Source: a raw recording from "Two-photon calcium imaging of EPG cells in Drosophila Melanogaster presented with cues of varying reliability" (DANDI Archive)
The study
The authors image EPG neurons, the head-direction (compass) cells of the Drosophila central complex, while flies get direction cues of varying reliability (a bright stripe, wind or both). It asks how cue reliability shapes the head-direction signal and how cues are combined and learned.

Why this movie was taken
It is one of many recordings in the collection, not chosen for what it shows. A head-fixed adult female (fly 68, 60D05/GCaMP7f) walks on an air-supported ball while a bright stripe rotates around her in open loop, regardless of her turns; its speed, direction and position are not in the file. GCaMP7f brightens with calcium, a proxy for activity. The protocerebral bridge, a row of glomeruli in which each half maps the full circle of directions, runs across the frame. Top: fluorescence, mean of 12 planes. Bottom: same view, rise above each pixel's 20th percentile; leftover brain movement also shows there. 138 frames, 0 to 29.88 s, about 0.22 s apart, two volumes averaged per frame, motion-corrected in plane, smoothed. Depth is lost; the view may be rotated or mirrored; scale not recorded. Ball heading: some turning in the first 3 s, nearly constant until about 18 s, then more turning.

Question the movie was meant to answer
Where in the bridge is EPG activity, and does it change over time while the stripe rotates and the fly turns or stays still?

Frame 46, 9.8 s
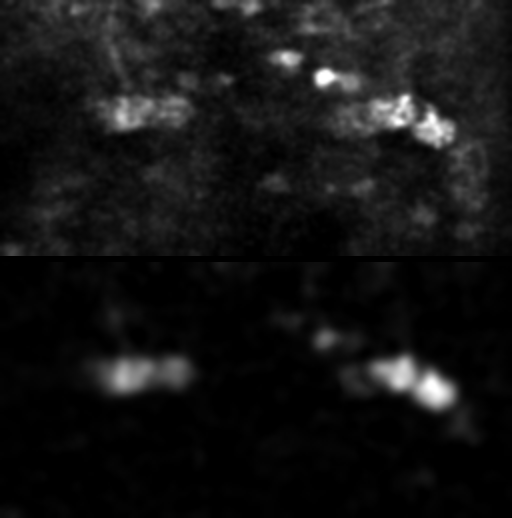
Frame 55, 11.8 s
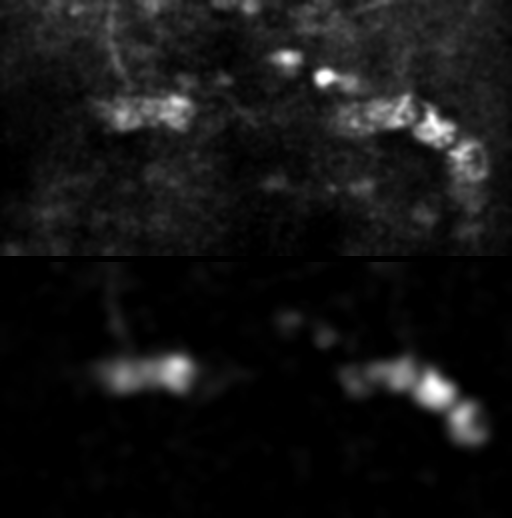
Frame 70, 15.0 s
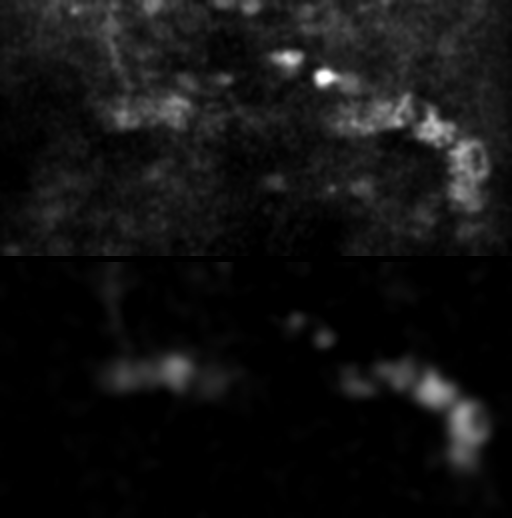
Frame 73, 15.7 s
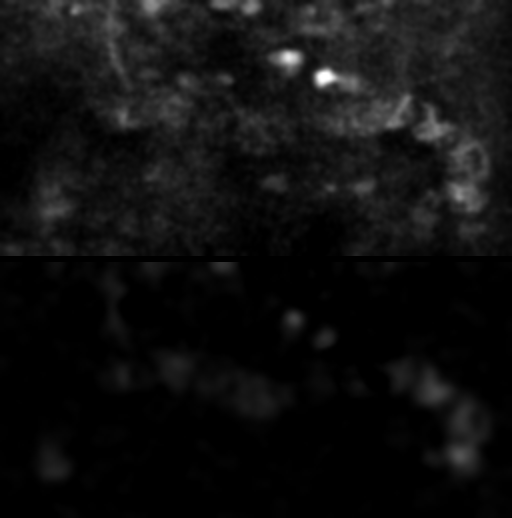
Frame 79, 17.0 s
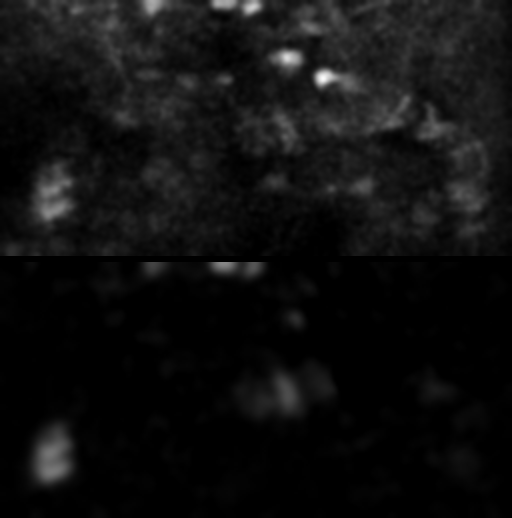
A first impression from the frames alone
A stationary tail persists behind the bump on the first lap but is erased on the second. Seen: from about 9.4 to 15.3 s, while ball heading is nearly constant, a weak separate lobe stays in the trailing inner glomerulus as the peak moves on. By 12.6 to 15.0 s it is not much dimmer than the glomerulus between it and the peak. On the second lap the same stretch nearly clears between 25.7 and 26.2 s and stays dark to 29.9 s, although the peak is brighter. Known: GCaMP7f decay lasts well under several seconds, and shared inhibition normally silences off-bump EPG neurons. Inference: the tail is probably continued firing. When she does not turn, self-motion integration may keep voting for the old heading while the stripe drags the main bump away; a stronger bump later may recruit enough Δ7 or ring-neuron inhibition to suppress it. This would be a visible trace of cue conflict.

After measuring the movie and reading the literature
One compass stretch stays lit behind the bump
In one recording of one fly watching a circling stripe, one segment of the compass map stayed about one-third active for nearly six seconds after the main activity moved on, then went dark at the same point of the next lap; the cause is untested, and standing still does not by itself explain it.

What could not be tested comes first. The stripe position is missing, ball heading stops at 27 s, planes are averaged, and there are only two laps, the second cut off by the end of the recording. Neither cue conflict nor inhibition can therefore be measured.

The fly's compass activity forms one bump in each half of the bridge. Here both bumps travelled along the bridge for nearly two laps as the stripe circled. The first reader saw a weak patch stay behind on lap 1 and vanish on lap 2. That is correct: 1 of 2 laps. One right-half glomerulus fell to about a third of its range by 9.75 s and stayed level until 15 s. At matched bump positions late in the passage it was 0.75-0.84 dF/F on lap 1 and 0.01-0.06 on lap 2, although just after the peak left lap 2 was slightly brighter.

The same glomerulus loses signal with a time constant of 0.46-0.76 s when activity stops, so slow indicator decay is out. In-plane shifts were tiny and the lap-2 background was not dimmer. The late patch has the glomerulus's texture, the early patch less so. A cell body whose signal this glomerulus fits best in 3 of 3 movies plateaus on lap 1 only; its fit without the tail is only modestly worse. Small fluctuations shared with dark neighbours mean depth motion or overlap, hidden by the 12-plane mean, could contribute. Pair-averaging of volumes cannot make a six-second plateau, and the clip is the whole recording.

Stillness is a poor explanation. She had been still since about 3 s, and 4 of 4 glomeruli the bump left early in that period went nearly dark. A still wrap in another trial left no tail. Amplitude did not predict the tail in a third trial, though its passes are too fast to be decisive.

The likeliest account, inferred, is that the lap-1 bump was slow and low with a trailing shoulder, and the lap-2 bump faster and brighter. On each site's own range the patch is the edge of a shoulder near 0.3-0.4, barely separated from its neighbour. Against this, the patch stayed flat while its neighbours declined.

Four other movies gave no clean repeat; one ambiguous plateau in the same fly is clean for under a second. The source paper already ties weaker cues to wider bumps and fits one bump per time point. What is new is one lap difference in one fly: a modest lead.

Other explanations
1) Self-motion 'vote' for an old heading while still (about 8%). For: ball heading is constant through the lap-1 tail. Against: it was constant from about 3 s, and 4 of 4 other glomeruli the bump left early in that still period (R288, R320, L52, L75) were at 0.04-0.12 of range 3 s after falling through half, R355 at 0.38; 0 tail in the still wrap of rec_15982105. Limit: ball heading is not given after 27 s, so turning in most of the dark lap-2 stretch is unknown.
2) Local persistence or hysteresis of one glomerulus's cells (about 10%). For: flat plateau, cell-body plateau. Against: 1 of 2 laps, no clean repeat, and R395 and L130 also hold 0.27 and 0.18 three seconds after leaving on lap 1.
3) Indicator decay (under 2%): 0.46-0.76 s at the same place.
4) Depth overlap, out-of-plane motion or light from the bright cell body (about 10%). The 12-plane mean cannot exclude it; shared fluctuation with L75 and R320 and weak early texture count for it. Late texture, sharp edge, small in-plane shifts and the lap difference count against it.
5) Different stripe position or offset on the two laps (remaining weight): cannot be run, stripe position is not in the file.

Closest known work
Nearest: PMC12321575 (opened, passages): same circuit and data; bump width and amplitude vary with cue strength. What is left as new is one lap-to-lap difference in the trailing glomerulus of one recording, possibly just an instance of bump broadening. PMC9729112 (opened, passages): EPG responses to a bar rotated at about 18 deg/s in open loop, bump amplitude per cue cycle and rising with turning speed; no trailing residue found in what I read. PMC5440168 (opened, passages): EPG bumps in both bridge halves, intrinsic or recurrent persistence raised as possible support for the bump; no residue found. PMC11365315 (opened, passages): model bump tracking a moving cue, no data. PMC9584540 (abstract only): multi-bump theory. PMC8115876 and PMC7753972 could not be opened.

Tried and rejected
Indicator decay: rejected. In-plane drift and background dimming: rejected. Depth motion: not excluded. Repeated frames: none, minimum frame difference 11 raw units, median 12.4. Display saturation: 0.1% of bridge pixels; the cell-body centre saturates, so its unsaturated rim was used. NMF mixed glomeruli, not used for numbers. One-sidedness: dropped, since left sites L95/L105 hold 0.23-0.32 in both laps and left and right glomeruli are offset, so no exact partner is defined. My first draft counted rec_15982105 as a partial repeat and said R355 matched or beat R395 throughout; both are narrowed here. The frame-difference printout in a check is invalid (integer wrap).

